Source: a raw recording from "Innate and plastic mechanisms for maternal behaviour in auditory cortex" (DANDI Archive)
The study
Virgin female mice can learn to retrieve isolated, calling pups while co-housed with a mother and litter. The authors imaged calcium in excitatory or inhibitory neurons of female auditory cortex during pure tones, pup calls and tempo-morphed calls, to ask how much call sensitivity is innate and how pup experience and oxytocin shape it.

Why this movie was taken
It is one of many recordings made to compare sound responses across stages of co-housing; it was not chosen for what it shows. Mouse NV36 (C57BL/6), initially pup-naive, was co-housed, tested for retrieval every 12 hours, and imaged here when she had just begun to retrieve. Pure tones in half-octave steps were played; sound times are not stored, so brightening cannot be matched to a tone. In vivo two-photon imaging, one grey panel: a calcium indicator (type not recorded) in excitatory neurons; a cell brightens as calcium rises with firing. About 3.9 frames per second, 59.14 s, raw frames 651-884 of 910. Three-frame running mean (0.8 s) and 0.9 px smoothing blur fast or fine events. Fixed contrast, gamma 0.85, enlarged 1.5-fold; no motion or bleaching correction. The authors note mirror alignment problems in this session. Scale not recorded; the picture may be rotated or mirrored.

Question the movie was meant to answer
Which excitatory neurons, if any, change in calcium while tones are played at this stage, and when and where in the field?

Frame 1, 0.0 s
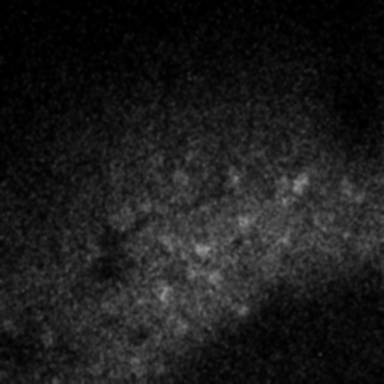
Excitatory neurons of the auditory cortex receive tone-driven input from the thalamus and from one another, and when they spike, voltage-gated calcium channels open and the indicator brightens within a fraction of a second, then fades over roughly a second as calcium is pumped out. In mouse auditory cortex generally, such firing is sparse and neighbouring cells often prefer different frequencies, so a tone series should recruit scattered, changing subsets. Here the tones probe a female who has just begun retrieving pups, a stage at which oxytocin and experience may be reshaping inhibition and tuning.

At this moment the network looks mostly quiet. About a dozen cell-sized patches stand modestly above a diffuse haze, probably neuropil: the mingled dendrites and axons of labelled cells. The brightest are a cell or close pair toward the upper edge of the labelled band and a few others scattered through its middle. One frame cannot tell whether these are firing or simply hold more indicator or resting calcium. The dark gaps within the neuropil are probably blood vessels, which exclude indicator. The broad dark flanks could be a large overlying vessel, tissue out of focus, weak expression or the noted mirror misalignment, so darkness there is not evidence of silent neurons.

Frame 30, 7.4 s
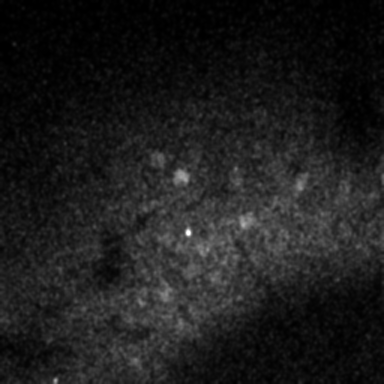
One excitatory neuron fires strongly while most of its neighbours stay near baseline. This cell, near the upper edge of the labelled band, was only faintly visible at the start. It brightens sharply between 4.9 and 6.1 s, then has lost much of that signal by 7.4 s though it remains above its starting level. A fast rise and slower fall is what a burst of spikes would produce: calcium floods in through voltage-gated channels, then is pumped out and buffered over a second or so. At the peak the cell forms a ring around a dimmer centre, probably cytoplasmic indicator around a nucleus that largely excludes it, with a short stub below that may be a proximal dendrite.

A tone or spontaneous firing could have driven it. A neighbour just beyond it roughly doubles its signal between 6.4 and 7.2 s, probably a small response of its own, a little more than a second after the first cell's peak. The intense speck at 7.4 s is far smaller than a soma. It builds in one place over several frames, which is too persistent for a single noise event, so it is probably a fine labelled process or a bright particle and cannot be counted as a cell firing.

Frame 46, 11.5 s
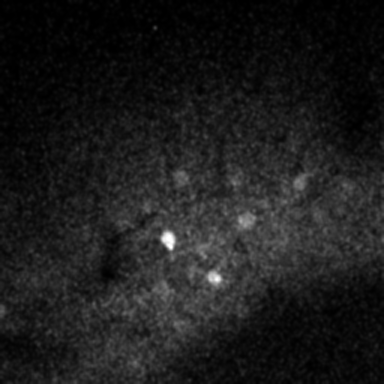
Activity moves to other excitatory neurons while the first recovers. A cell at the far-left edge of the field fires briefly, rising from 7.7 s to a peak at 8.4 s and nearly recovered by 10 s. A cell in the lower middle of the labelled band, barely above the neuropil at 10.2 s, is bright by 10.8 s and still bright at 11.5 s. The mid-band cell, faintly visible until now, rises modestly over the same half second and begins to fall back. A third, closer to the probable vessel, shows no rise at 10.8 s yet is the brightest cell at 11.5 s, where it reaches the display ceiling. All probably fired bursts that let calcium in faster than it could be cleared. Cortical neurons usually answer tone onset within tens of milliseconds, so the staggered rises suggest separate drives, perhaps different tones, though spontaneous firing remains possible. Neuropil and most other somata change little, which argues against a field-wide brightness shift.

The first neuron keeps dimming gradually through 11.5 s, so its decay takes several seconds, slower than I first suggested; slow indicator kinetics or some continued firing could explain that.

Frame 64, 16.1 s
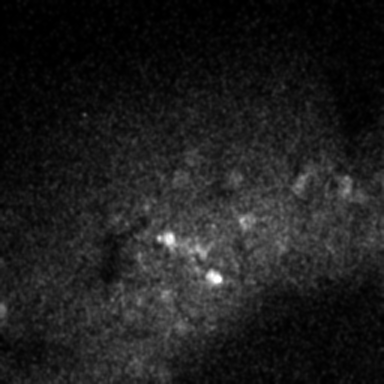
The excitatory neuron beside the probable vessel holds high calcium for about four seconds, while the lower-middle neuron recovers and then probably fires again. The vessel-side cell sits at the display ceiling from 11.5 to 15.4 s, with the largest clipped area near 12.3 s, so its true peak and any early decline are hidden. A thin process extending from its tapered soma, probably a proximal dendrite, is visible through 14.6 s. The lower-middle cell fades almost into the neuropil by 14.6 s, so clearance can return a cell near baseline in about three and a half seconds. The vessel-side cell's longer plateau therefore suggests repeated spiking, although a saturated indicator or heavier calcium buffering could also prolong it.

At 15.4 s a third neuron, lying between these two, brightens. By 16.1 s the lower-middle cell is strongly bright again, consistent with a new burst, and signal is beginning to rise in a body between the vessel-side and third neurons, in the far-left cell and at the far right. Several cells switching on together suggests a shared drive. The tissue shifts slightly sideways near 15.4 s and the vessel-side soma becomes rounder, so its dimming from 15.4 s could be clearance, a small focal change or both.

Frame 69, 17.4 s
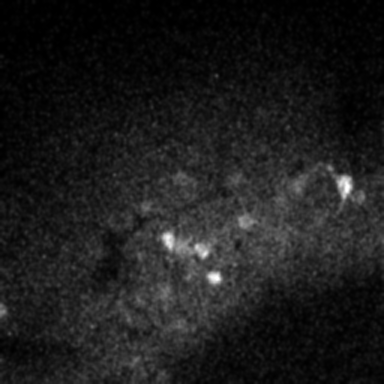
Several excitatory neurons now hold high calcium at once, led by a fourth neuron at the far right of the labelled band. It is only a dim patch at 16.1 s, brightens steeply to about 16.9 s and stays bright at 17.4 s. Two thin processes light up with its soma, one arching from its top and one tapering below. They are probably proximal dendrites, where back-propagating spikes would open calcium channels too. A small body touching it, the far-left cell and a body between the vessel-side and third neurons also rise and peak between 16.6 and 16.9 s.

The third neuron climbs until about 16.9 s and then eases slightly. The lower-middle cell begins to dim after 16.4 s. So many peaks within half a second suggest a shared drive, perhaps one tone or local recurrent excitation, although overlapping separate responses or coincident spontaneous firing remain possible.

The vessel-side neuron keeps losing signal until about 17.1 s and has just begun to climb at 17.4 s as its tapered outline returns. Clearance followed by a new burst would explain this, though a small focal change could contribute. The tissue is otherwise well registered as the far-right cell rises, so that rise is real calcium entry.

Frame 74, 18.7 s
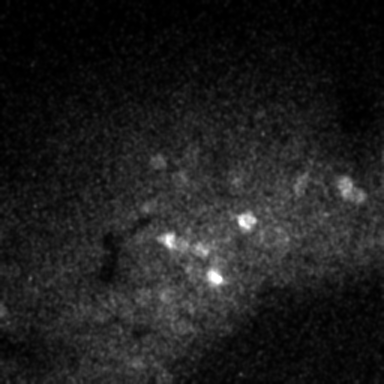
Two excitatory neurons probably fire almost together while others recover. The mid-band cell starts to brighten near 18.2 s and rises steeply to 18.7 s, showing a bright rim around a dimmer centre. This is a stronger response than its small rise at 11 s. The lower-middle neuron, which had dimmed until about 17.9 s, climbs again over the same half second, consistent with a third burst. A shared input, perhaps one tone driving both, would explain the near-simultaneous rises, although 0.8 s averaging hides their true order. The faint cell beyond the upper-edge neuron, which rose near 7 s, also starts to brighten at 18.4 s and is distinct by 18.7 s, so it probably belongs to the same bout.

The vessel-side cell climbs to a second peak near 17.9 s and then eases, probably after a further burst. The far-right neuron loses calcium over roughly a second, its thin processes fading before its soma, as faster clearance from small volumes would predict, while the small body touching it strengthens again. The third neuron dims slightly. Cell outlines change a little, so a small focal shift may exaggerate the minor changes, but the tissue hardly moves as these selective rises occur.

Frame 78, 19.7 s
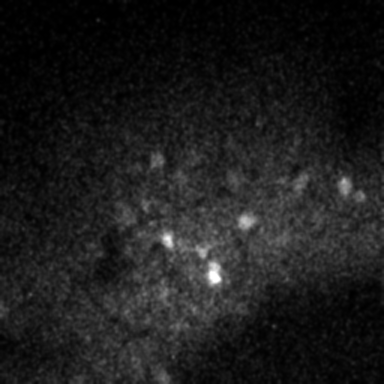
The lower-middle neuron keeps its calcium high, and a second compartment touching it, on the side toward the third neuron, now lights up. This lobe is only a faint haze at 18.7 s, appears at 18.9 s, is strong from 19.2 to 19.5 s and has eased a little by 19.7 s. A narrow waist and its rise after the soma was already bright suggest a separate neighbouring neuron firing; a thick proximal dendrite would normally brighten with its own soma. Focus drift bringing a dimmer structure into the plane could also contribute.

The faint neighbour of the upper-edge neuron peaks at about 19.2 s, roughly three times its resting signal, and then starts to fall, which is the course of a short burst. The mid-band neuron holds its peak until about 18.9 s, then loses much of its signal by 19.7 s, as expected when calcium is cleared after a short burst. The third and vessel-side neurons dim more gently. The vessel gap blurs and the mid-band cell's rim disappears over the same second, so a focal shift may add a little to this dimming.

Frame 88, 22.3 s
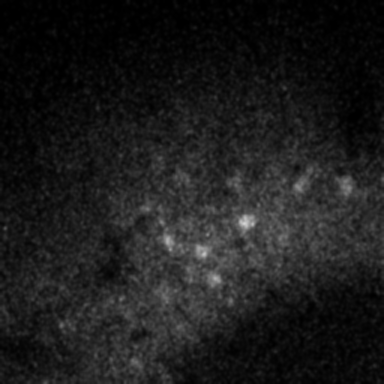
The recruited neurons are now mostly clearing calcium, and no new cell fires strongly. The lower-middle neuron falls steadily from 19.7 s to a modest patch by 22.3 s, in keeping with its earlier recovery, as pumps and exchangers remove calcium and little new spiking replaces it. The lobe touching it is nearly gone by 21.0 s, while the soma is still bright. That separate time course fits a neighbouring neuron after a brief burst, though a dendrite or focus drift could also explain it. The neighbour of the upper-edge neuron also sinks back, and the vessel-side neuron declines gradually after its second peak.

The mid-band neuron is the exception: it dims until about 21.0 s, then recovers modestly by 21.8 s and stays bright, perhaps after a few more spikes. The third neuron barely changes. The tissue shifts slightly after 21.5 s, however, so movement could contribute to the mid-band rise. The quiet may be a gap between effective tones or simply sparse spontaneous firing.

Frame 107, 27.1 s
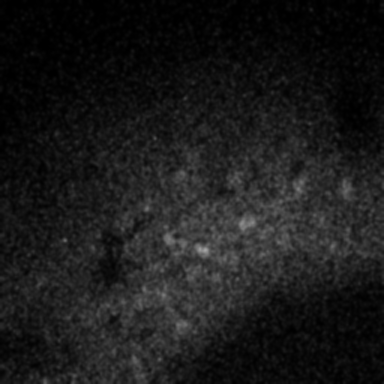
Three excitatory neurons probably fire together, then the network drifts back toward rest. Between 22.3 and 23.0 s the mid-band neuron, the third neuron and the far-right neuron all brighten, while the lower-middle neuron stays low and the vessel-side neuron does not join them. The tissue moves slightly sideways just as they rise, but that selectivity favours spiking in a subset over a field-wide shift. It also makes the mid-band cell's small earlier rise more likely to be real calcium entry. A shared drive, perhaps one tone or local recurrent excitation, could link the three cells, although coincident spontaneous firing remains possible. The far-right neuron now fires with partners that differ from those of its burst near 17 s.

The far-right cell falls from 23.0 s, pauses at a lower level until about 24.8 s, then drops by 25.6 s; the other two decline more gradually, reaching modest levels by 27.1 s. The lower-middle cell is almost lost in the neuropil. Calcium clearance with little new spiking explains most of this, though changing outlines by 27.1 s leave room for a small focal contribution.

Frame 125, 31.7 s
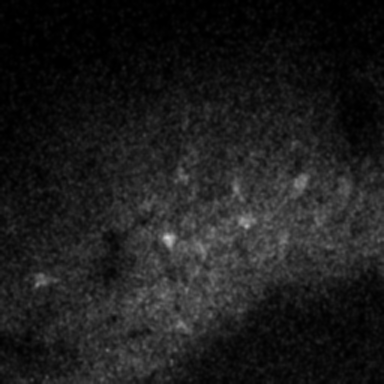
The vessel-side neuron fires again, and a previously silent structure across the vessel joins more than a second later. The vessel-side cell is a dim patch at 27.9 s, bright by 28.7 s and strong until about 30.2 s with two close peaks, then eases through 31.7 s. Its triangular soma tapers into a short process, probably a proximal dendrite, which suggests a pyramidal cell. The steep rise and slower decline fit a fresh burst or two followed by calcium clearance.

The structure across the vessel is barely detectable at 29.4 s, but by 30.2 s several tapering arms and a bright bead are lit, with no rounded soma between them. It is probably a branched stretch of dendrite, or the fringe of a neuron whose soma lies outside the plane. It has faded considerably by 31.7 s, consistent with a brief burst invading it. The delay after the vessel-side cell suggests separate drives, perhaps different tones, though spontaneous firing remains possible.

The mid-band neuron dips at 28.7 s, rises by more than half to 29.7 s, about when the branched structure lights up, and then declines; it may have shared that drive. The third neuron changes little. A field-wide shift would not explain these selective, staggered rises.

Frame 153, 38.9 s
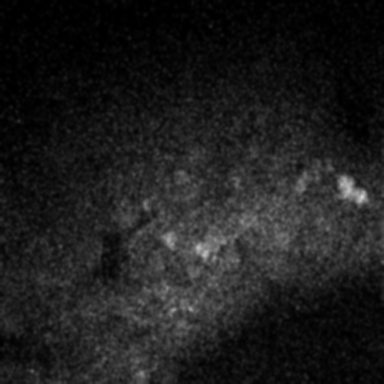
The far-right excitatory neuron becomes active again, probably in two bouts, and a cell touching it joins at the end. It is faint at 33.0 s, bright at 34.1 and 35.3 s with a thin tapering process below, dimmer at 36.6 s, then brighter than before at 37.6 s. The dip and rebound suggest a second burst adding calcium before the first was cleared. The adjoining body, which also rose beside it near 17 and 18.7 s, is absent at 37.6 s but strong at 38.9 s; appearing after its partner was already bright, it is probably a second neuron, perhaps sharing input.

The third neuron also begins to brighten between 38.4 and 38.9 s, while the neuropil rises by about a tenth from 37 s, so local dendrites and axons may be taking on calcium too. Meanwhile the vessel-side cell rises again to a small peak at 32.5 s, probably a few more spikes, and then drops to a modest level by 36.6 s. The branched structure across the vessel is nearly lost by 34.1 s, and the mid-band cell fades into neuropil. Vessel edges sharpen slightly at 38.9 s, so a small focal shift may add to the last changes, though it would not explain the repeated far-right response.

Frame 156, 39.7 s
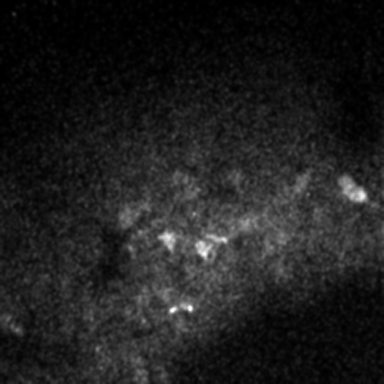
Several cells and fine processes take on calcium within the same second, probably in a coordinated bout of activity. The third neuron strengthens to a sharper soma, a thin process resolves just beside it, the vessel-side neuron climbs with its tapered pyramidal outline, and a body on the far side of the vessel gap begins to emerge. Lower in the band, a short arched structure, barely visible at 38.9 s, is bright by 39.2 s and stays so. It is probably a dendrite segment or the rim of a soma. The neuropil is also raised, by about 15 per cent over its level at 36 s, as expected if many unresolved dendrites and axons are active. The arched structure levels off by about 39.4 s, but the vessel-side cell is still rising at 39.7 s, so they do not step up together as a simple refocusing would make them. The tissue scarcely moves sideways. A small focal change cannot be excluded, since fine structures are the most sensitive to it. One shared tone, recurrent excitation or a change in the animal's state could drive such a bout.

At the far right, the inner body of the touching pair dims while the outer one stays bright and shows a fine process. This divergence supports two neurons with different calcium histories.

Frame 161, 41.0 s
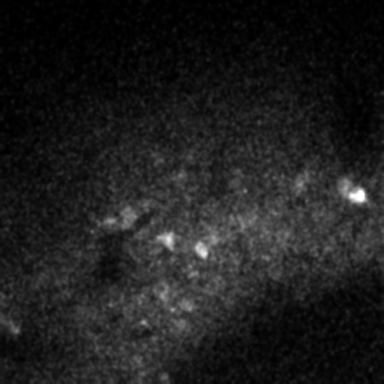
The outer cell of the far-right pair takes on more calcium while its inner partner loses some, probably because only the outer one fires again. The outer soma brightens progressively from about 40.2 s and is the brightest cell by 41.0 s, whereas the inner body fades. That divergence strengthens the case for two neurons.

The bout that began near 39 s peaks at different moments in different places. The vessel-side neuron is strongest near 39.9 to 40.2 s, with a thin process below its soma, then eases. The third neuron peaks at about 40.2 s; its neighbouring process appears to join its soma then, so it is probably that cell's dendrite, and it fades before the soma does. Quicker clearance from a thin branch could explain this. The arched structure also dissolves into a soft patch. A body on the far side of the vessel gap climbs gradually to 40.2 to 40.7 s, roughly three times its resting level, before easing, and a thin process lights up at the far-left edge. The neuropil stays raised until about 40.7 s and then drops. These smooth, staggered courses favour calcium entry and clearance, although a small focal change could still help to reveal the faintest shapes.

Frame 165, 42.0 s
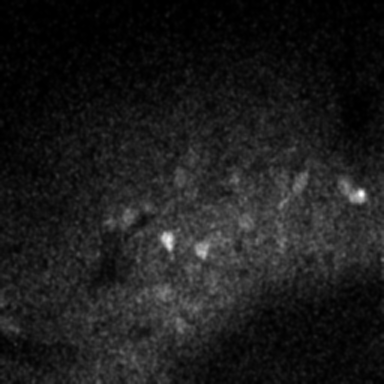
The outer far-right neuron is now clearing calcium: it loses signal steadily from 41.0 to 42.0 s, as expected when pumps and exchangers outpace entry after its recent burst. Its inner partner fades only modestly. The third neuron and the body across the vessel gap also decline, and the neuropil settles toward its earlier level, so the bout that filled the last two seconds is ending.

A few structures sharpen without brightening much. Inward of the far-right pair, a spindle-shaped soma sharpens from a hazy patch, and by 41.7 s a thin process lies in line with its lower end, probably its dendrite passing into the plane. A faint round body in mid-band, at the mid-band neuron's position, resolves between 41.5 and 41.7 s. These are probably weakly active cells made clearer by small tissue movement.

The vessel-side neuron is the exception. It brightens by about a fifth between 41.7 and 42.0 s as the other active cells dim, which suggests renewed spiking, although its soma also narrows and shows a process below, so focus could contribute.

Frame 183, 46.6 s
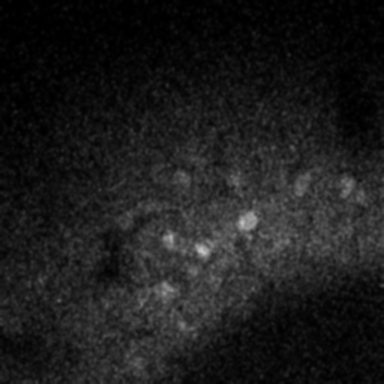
The mid-band excitatory neuron probably fires a fresh burst at the end of this interval, while the two cells that dominated earlier clear calcium. The mid-band soma stays a faint patch through 45.8 s, then by 46.6 s is clearly bright, a broad disc filled almost evenly. A rise that steep fits rapid calcium entry. It sits where I described a faint round body at 41.7 s, so that was the same cell at rest.

The third neuron dims until about 44 s and recovers from about 45.3 s, before the mid-band cell rises, perhaps with a few spikes of its own. Another cell, low in the band between the vessel and the lower-middle neuron, brightens by about a third between 46.0 and 46.6 s and may be joining in. The lower-middle neuron itself stays at rest.

The vessel-side neuron brightens further to 42.5 s, then falls, with a brief pause near 44 s, to a modest level by 45.8 s even as the vessel outline fluctuates, which favours calcium clearance and makes its rise more credible as spiking. The outer far-right neuron fades nearly into the neuropil, leaving its inner partner slightly brighter.

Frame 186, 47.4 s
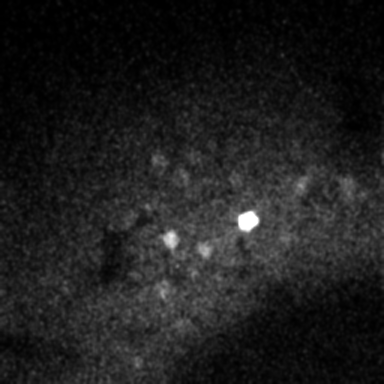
The mid-band excitatory neuron takes on a very large calcium load, turning the probable burst at 46.6 s into a convincing one. Its soma brightens steeply by 46.9 s, reaches the display ceiling across its whole area by 47.1 s and stays there at 47.4 s. The vessel-side cell also reached that ceiling at 11.5 to 15.4 s, so the two loads cannot be ranked. Sustained or high-rate spiking probably brings calcium in faster than pumps remove it, although clipping hides the true peak and whether entry is still continuing. Neuropil rises only a few per cent, so neither a focal step nor a shared brightness change would explain this.

The vessel-side neuron changes little through 47.1 s, then brightens clearly at 47.4 s, probably from a new burst, and the faint neighbour of the upper-edge neuron doubles over the same half second. Their delay suggests a separate drive or later recruitment; spontaneous firing remains possible. The low cell that rose at 46.6 s peaks by 46.9 s and is already falling at 47.4 s, as after a brief burst. The third neuron barely changes. The tissue starts to shift sideways meanwhile, so movement may contribute to the smaller changes.

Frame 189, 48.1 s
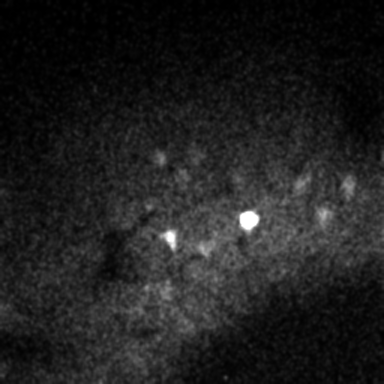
The vessel-side excitatory neuron takes on more calcium while the mid-band neuron stays at its high level, so two separate cells are now strongly active together. The vessel-side soma brightens further by 47.6 s, peaks near 47.9 s and has just begun to ease at 48.1 s. Much of that rise comes before its outline narrows into the tapered pyramidal shape, which makes a burst of spikes a better explanation than focus alone. The mid-band soma remains clipped throughout, about a second in all, so continued firing, slow clearance or slow indicator decay could each be sustaining it. The neighbour of the upper-edge neuron stays raised too, at more than twice its resting signal.

Another soma, between the mid-band neuron and the far-right pair, is barely suggested at 47.9 s and distinct by 48.1 s, when its signal has more than doubled. It is probably starting to fire, perhaps to a later tone or spontaneously. The neuropil rises by several per cent over the same frames, which suggests broader recruitment. However, the tissue is displaced sideways by about an eighth of a soma, the largest movement so far, and the third neuron becomes more angular, so movement may contribute to the faintest changes.

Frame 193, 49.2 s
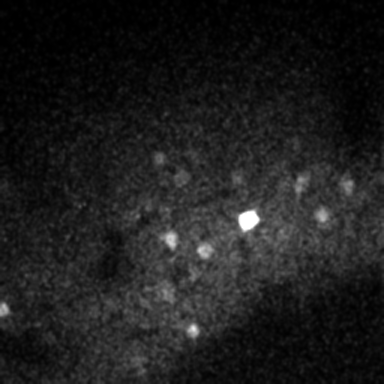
A wider group of excitatory neurons is recruited. Two small cells, near the lower margin and at the far-left edge of the labelled band, light up while the third neuron takes on calcium again. The third neuron climbs from 48.1 to about 48.6 s as a rounded soma, consistent with a modest new burst. The two small cells start to rise at 48.6 s, and both are brighter still at 49.2 s. The far-left cell had fired before, near 8.4 and 16.6 s; the one at the margin was silent until now. A shared drive, perhaps one tone, could have recruited them. The newcomer between the mid-band cell and the far-right pair strengthens to about three times its resting level by 48.6 s, then eases, so it was firing briefly. The neighbour of the upper-edge neuron peaks at 48.6 s and starts to fall.

Neuropil is highest at about 48.3 s and then declines, as if the bout is already passing its peak. The tissue is displaced sideways throughout, which could reveal a little more of a cell at the field's edge but would not triple the signal of cells inside it. The vessel-side neuron loses signal steadily, as expected when clearance overtakes entry. The mid-band neuron remains clipped after roughly two seconds, and its clipped area grows again to 48.6 s, which suggests a further burst rather than a single load slowly clearing.

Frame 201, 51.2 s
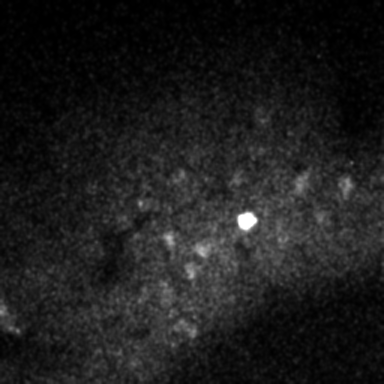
The network is mostly clearing calcium, while the mid-band excitatory neuron stays at the display ceiling, now for about four seconds. That matches the vessel-side cell's plateau at 11.5 to 15.4 s and again suggests prolonged or repeated spiking, or slow unloading of a very large calcium load. Its clipped area shrinks by about a quarter to 50.4 s and has begun to grow again by 51.2 s, so calcium probably fell and then rose out of sight.

The small newcomer between it and the far-right pair fades steadily from 49.4 s almost into the neuropil by 50.9 s, in keeping with clearance after a brief burst. The cell at the lower margin declines just as smoothly, halving in about a second after its peak at 49.4 s, and the far-left cell does much the same. The vessel-side and third neurons each dip near 49.5 s, rise modestly together to about 50.1 to 50.4 s, then dim, probably after a few shared spikes.

Two faint structures appear as these fade. A small soma below the third neuron emerges from 50.9 s, and a thin process beside the far-left cell starts to brighten. The tissue has returned close to its earlier position, so weak firing is a reasonable explanation for both, although a small focal change remains possible.

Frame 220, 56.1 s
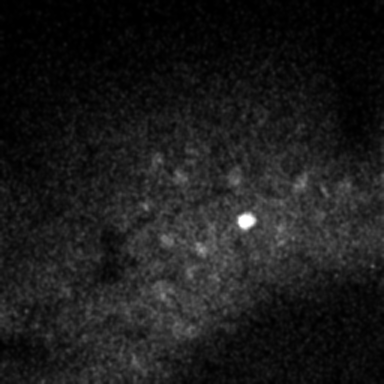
The network drifts toward rest, while the mid-band excitatory neuron remains at the display ceiling, now for about nine seconds, probably through repeated bursts. Its clipped area recovers slightly to about 52.7 s, falls by nearly two thirds by 54.8 s, rebounds to 55.6 s and falls again by 56.1 s. The neuropil around it does not rebound, and slow clearance of one load would not climb again, so renewed calcium entry near 55 s is the likeliest reading, with some contribution from focus. One brief tone response could not sustain this. The vessel-side neuron showed a comparable history, staying high for about nine seconds from 11.5 s through at least one further rise.

The vessel-side neuron dims gradually, the third neuron holds until about 53 s and then fades, and the far-right soma sinks into neuropil by about 55 s. The far-left cell fades, while the thin process beside it peaks near 52 s and is nearly gone by 54.5 s. Clearance with little new spiking fits these losses.

Three structures go against this trend. A neuron above the mid-band cell brightens from 54.5 s and peaks near 55.0 s with a short stub below; a thin streak near the far-right pair peaks at about 55.3 s; and the neighbour of the upper-edge neuron rises to a small peak near 55.8 s. Their prompt fading and staggered peaks suggest small bursts, close in time to the mid-band cell's rebound.

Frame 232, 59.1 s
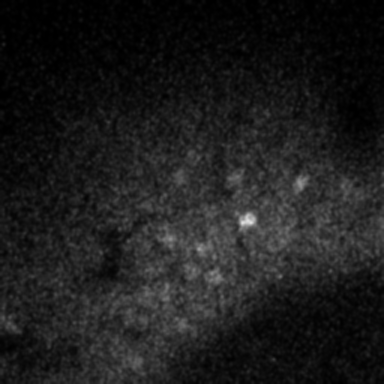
The mid-band excitatory neuron finally unloads its calcium, so its roughly ten-second plateau is reversible. Its soma leaves the display ceiling between about 56.6 and 57.3 s, then declines more gently, and by 59.1 s it is uneven, still the brightest cell. Clearance now outpaces entry, probably because repeated firing has slowed or stopped. Recovery to a fraction of its peak within about three seconds argues against any lasting failure of calcium handling. Neighbouring neuropil stays nearly constant, so focus alone is a poor explanation.

The vessel-side neuron eases further, and the third neuron stays low. Against this trend, a cell at the lower-middle neuron's position emerges by 58.1 s, strengthens at 58.6 s and then softens, consistent with a small burst, perhaps tone-driven or spontaneous. A faint body beside it is also visible then. The thin process at the far-left edge comes up again around 57.3 to 58.1 s and then eases slightly. The tissue shifts sideways a little near 58.4 s, so movement may have helped reveal the faintest of these.

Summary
Excitatory neurons in auditory cortex admit calcium when they spike, then clear it by pumps and buffering; thalamic and local cortical input determines which cells fire. Here strong activity stayed sparse: a handful of cells fired strongly, while most somata changed little and the neuropil rose at most by about a fifth. A cell near the upper edge of the labelled band led at about 5-6 s. The lower-middle and vessel-side neurons followed at 10.8-11.5 s, the latter clipped from 11.5 to nearly 16 s. The third, far-right and far-left neurons rose at 15.4-17 s. The mid-band and lower-middle cells rose nearly together by 18.7 s, and the mid-band, third and far-right cells by 23.0 s. The vessel-side neuron fired again near 28.7 s, and the far-right pair was active from 34 to 41 s. Several cells, fine processes and neuropil rose together at 39-41 s. The mid-band neuron was clipped from 47.1 to about 57 s, as a wider group fired at 47-49 s, and declined by 59.1 s. Most bursts halved within one to three seconds.

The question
The movie answers this partly. It shows clearly that a scattered subset of excitatory neurons changes calcium, and roughly when. The best-supported cells are the mid-band (18.7, 22.8 and 47.1 s), lower-middle (10.8, 16.4 and 18.7 s), vessel-side (11.5, 28.7, 39.9 and 47.6 s) and far-right neurons (16.9, 22.8 and 38 s), with the outer cell of the far-right pair at 41 s. The upper-edge cell at 5.9 s and its neighbour (7.2, 19.2 and 48.6 s), the far-left cell (8.4, 16.6 and 49.4 s), the third neuron and the small cells that fired at 48-49 s are also convincing, with rapid rises and slower falls. Movement was small, at most about an eighth of a soma, and the static tissue pattern stayed similar, so focus leaves only the faintest shapes in doubt. The structure across the vessel is probably a branched process. Without sound times, no rise can be assigned to a tone or separated from spontaneous firing. One animal at one stage cannot show an effect of pup experience or oxytocin.

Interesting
1. The mid-band neuron held a roughly ten-second plateau after a much shorter response at 18.7 s. Its clipped area shrank and grew again more than once, most clearly near 55 s, which favours repeated bursts over slow clearance of one load. The vessel-side cell stayed high for about nine seconds from 11.5 s, and long episodes also occur in another mouse at this stage and in this mouse before co-housing, so they are not a mark of this session. I am confident the plateau was prolonged and reversible, moderately confident of repeated entry. Targeted electrical recording with unclipped imaging would test it.

2. Several neurons fired repeatedly but with changing partners: the mid-band cell rose with the lower-middle cell at 18.7 s, then with the third and far-right cells at 23.0 s. Neuropil rose with population recruitment, and small tissue displacements tended to precede neuropil rises. Overlapping tuning, shifting ensembles or changes in the animal's state could explain this; in other mice, a subset of auditory cortical neurons changes activity around brief whisking twitches, which tones can also trigger (PMC13326863). Confidence is high for repeated firing, low for cause, and movement itself may alter brightness. Time-stamped tones, silent periods and video of the animal would test it.

3. Two touching bodies at the far right were bright together at 18.7 and 38.9 s, then diverged by 41.0 s. They may be neighbouring neurons sharing some input. Confidence is moderate that they are separate cells, low that input is shared. A structural z-stack, motion-corrected traces and paired recordings would help.

